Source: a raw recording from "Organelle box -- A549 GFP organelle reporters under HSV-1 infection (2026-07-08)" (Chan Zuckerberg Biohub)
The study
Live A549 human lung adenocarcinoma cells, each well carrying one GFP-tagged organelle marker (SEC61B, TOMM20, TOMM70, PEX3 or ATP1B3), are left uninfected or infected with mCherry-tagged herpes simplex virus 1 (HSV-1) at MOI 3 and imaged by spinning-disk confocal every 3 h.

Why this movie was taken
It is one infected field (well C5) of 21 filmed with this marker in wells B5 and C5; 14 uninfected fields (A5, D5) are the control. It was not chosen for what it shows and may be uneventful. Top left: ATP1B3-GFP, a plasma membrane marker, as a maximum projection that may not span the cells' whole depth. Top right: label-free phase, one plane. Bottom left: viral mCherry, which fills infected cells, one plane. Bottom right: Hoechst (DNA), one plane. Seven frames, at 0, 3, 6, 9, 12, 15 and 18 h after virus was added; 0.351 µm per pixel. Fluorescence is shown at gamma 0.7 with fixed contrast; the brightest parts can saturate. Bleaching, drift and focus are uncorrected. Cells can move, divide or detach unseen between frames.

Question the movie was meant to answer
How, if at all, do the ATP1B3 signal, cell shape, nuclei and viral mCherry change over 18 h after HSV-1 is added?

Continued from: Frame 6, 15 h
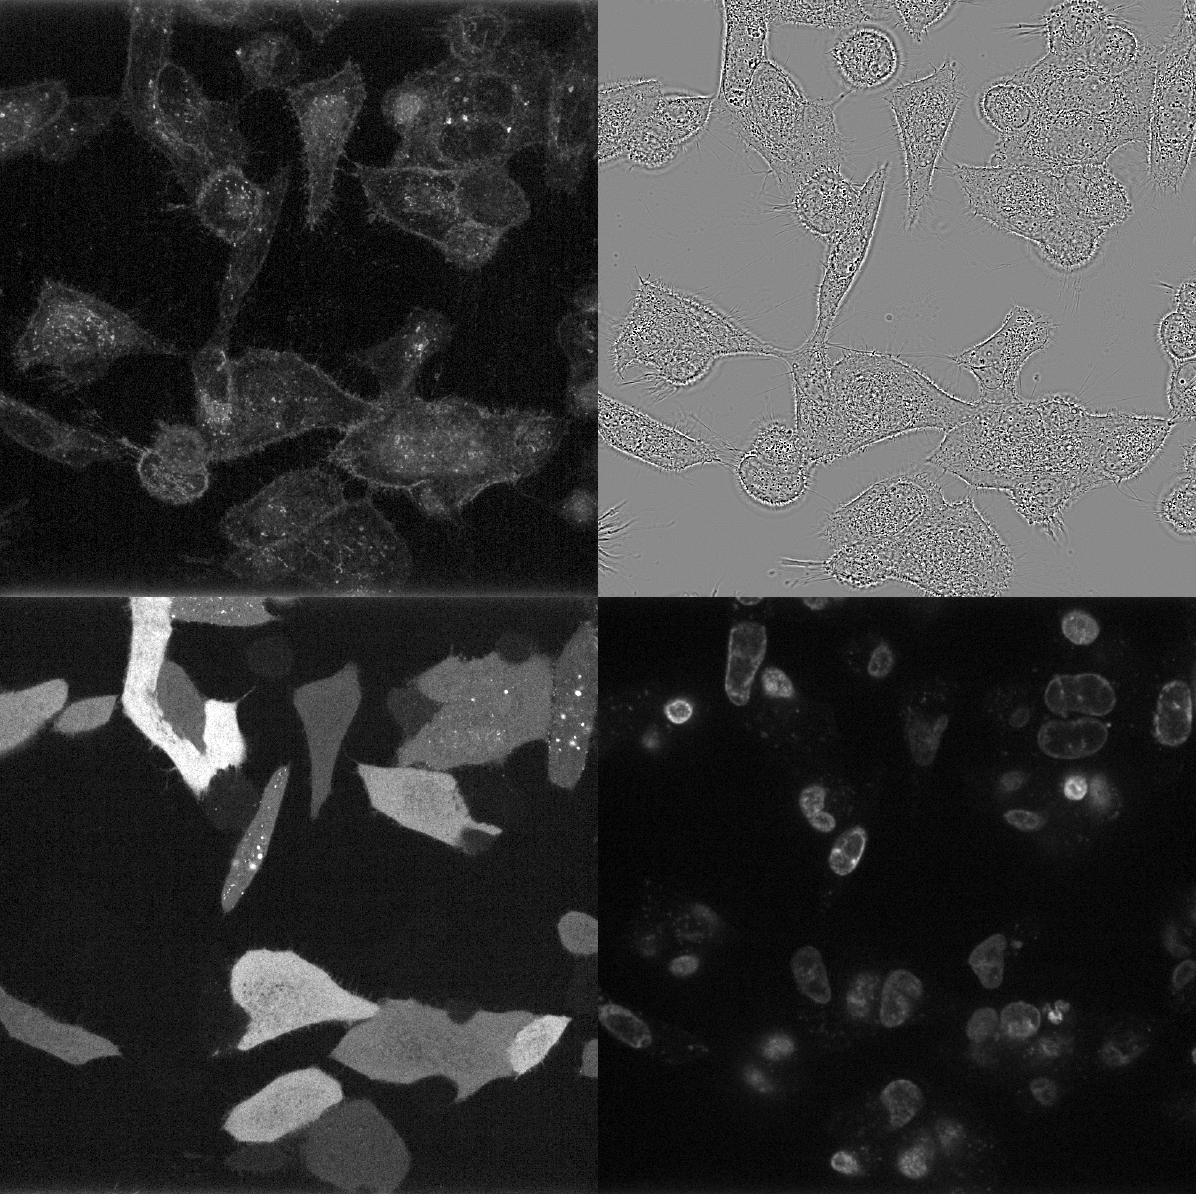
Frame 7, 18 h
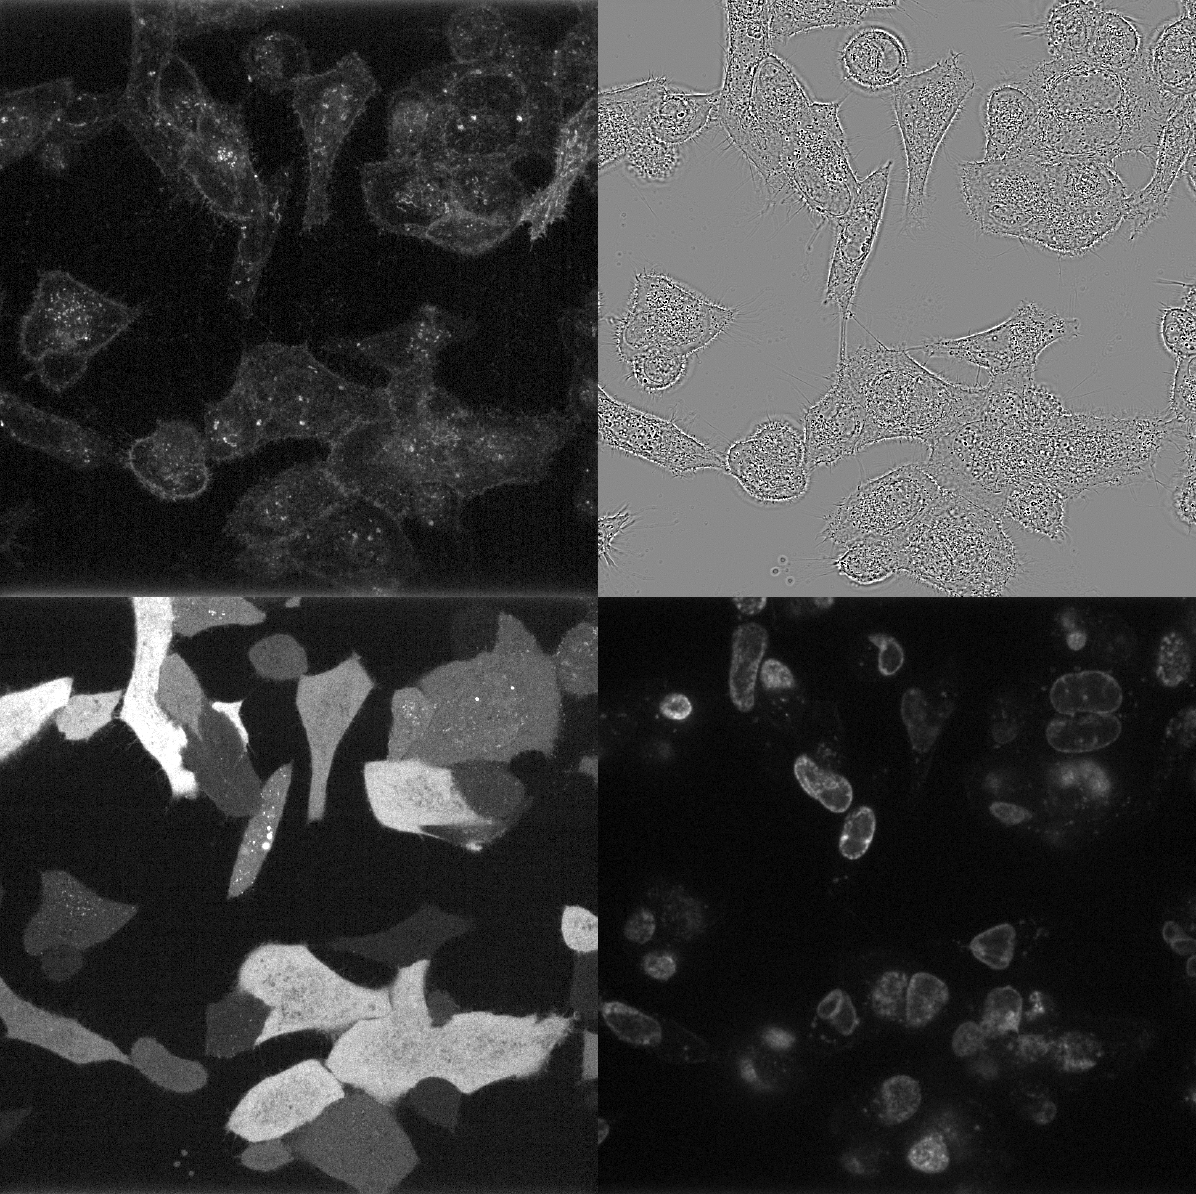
Viral gene expression is now nearly field-wide, covering about 80% of the cell-occupied area. Several cells that were dark at 15 h contain mCherry, including the rounded cell beside the triangular cell. Its signal supports delayed expression over the block suggested earlier, though secondary spread remains possible.

Rounding is also reversible: the rounded cell between the hooked and spindle cells has flattened and elongated, with faint mCherry and a long nucleus whose Hoechst-rich rim suggests replication compartments.

The broad cell's mCherry has roughly doubled to the level of the small bright cell at its end, whose own level has hardly changed, and the boundary between them has disappeared. Cell fusion and cytoplasmic mixing could do this, as HSV-1 glycoproteins can fuse cells, but rising expression or overlap could too.

ATP1B3 still outlines many cells, but the broad cell's surface haze and margin have weakened. Across the field the mean signal over cells is about three-quarters below 0 h, while uninfected fields imaged alike lost only 11–26%, so bleaching cannot explain most of it. The loss does not follow reporter level: mCherry-positive areas are no dimmer in ATP1B3 than negative ones, although the brightest cell, fringed and at the right edge, has little mCherry. Reduced synthesis, altered trafficking and thinning remain open. Most infected cells remain attached at 18 h.

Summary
HSV-1 appears to have taken over this A549 sheet cell by cell. From other work, the virus replicates its DNA in the nucleus, suppresses host synthesis and remodels host membranes. At 0 h the sheet was crowded and dividing, with ATP1B3 along contacts and across cell surfaces. No mCherry was visible at 0 or 3 h. Viral expression appeared in one cell, or two joined cells, at 6 h, three clearly by 9 h, about 15 by 12 h and about 80% of the cell-covered area by 18 h, at very different levels. Cells retracted from 6 h, mostly before making visible mCherry, and cell cover fell from about 83% to below 60% by 12–18 h. From 9 h, and most clearly at 15–18 h, nuclei showed Hoechst-rich rims around dim interiors, consistent with replication compartments displacing chromatin, as described elsewhere (PMC6832731). ATP1B3 haze faded across the field, leaving thin margins and puncta. Some cells rounded, but most expressing cells stayed attached at 18 h.

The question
The movie, read beside four uninfected fields, answers most of this. The rise and asynchrony of mCherry are clear (6, 9, 12, 15 and 18 h); uninfected fields stay at background. Retraction goes with virus exposure: uninfected sheets spread to cover about 87–96% by 18 h and their nuclear counts rose 1.6–2-fold, whereas nuclei here did not increase, although lost focus hides some. Mean ATP1B3 over cell areas fell about 74%, as it did in a field of the other infected well, against 11–26% in uninfected fields, so bleaching explains only a minor part. The fall passes the controls by 6 h, before most cells show mCherry, and is no greater in mCherry-positive cells. Host shutoff, altered trafficking and cell thinning cannot be separated. Nuclear rims recur in the other infected well, while uninfected nuclei generally stay textured at 18 h; focus varies and viral DNA is unlabelled.

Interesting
1. Cells retracted and lost ATP1B3 haze before most made visible mCherry (6–9 h), while uninfected sheets closed their gaps. Early viral products acting below reporter detection could do this, as could signals or inoculum components acting on all cells. The order and the link to virus-treated wells are clear; the mechanism is not. Compare UV-inactivated virus and stain for ICP4 and focal adhesions.

2. The broad cell and its small neighbour reached one mCherry level between 15 and 18 h, above clustered nuclei. The broad cell roughly doubled while the small one hardly changed. This could be cell fusion. Mixing alone should dilute the brighter cell, so expression must also have risen. Confidence is low to moderate. Image faster, mix differently labelled cells, or use virus lacking glycoprotein B.

3. A rounded cell near the spindle cell respread by 18 h while gaining mCherry and a rimmed nucleus, so rounding need not mean death. It could reflect temporary adhesion loss or cortical contraction; in other cells, partial loss of adhesion is enough to trigger rounding (PMC10165398). Confidence is moderate, limited by 3 h tracking. Test with frequent imaging, a caspase reporter and a ROCK inhibitor.

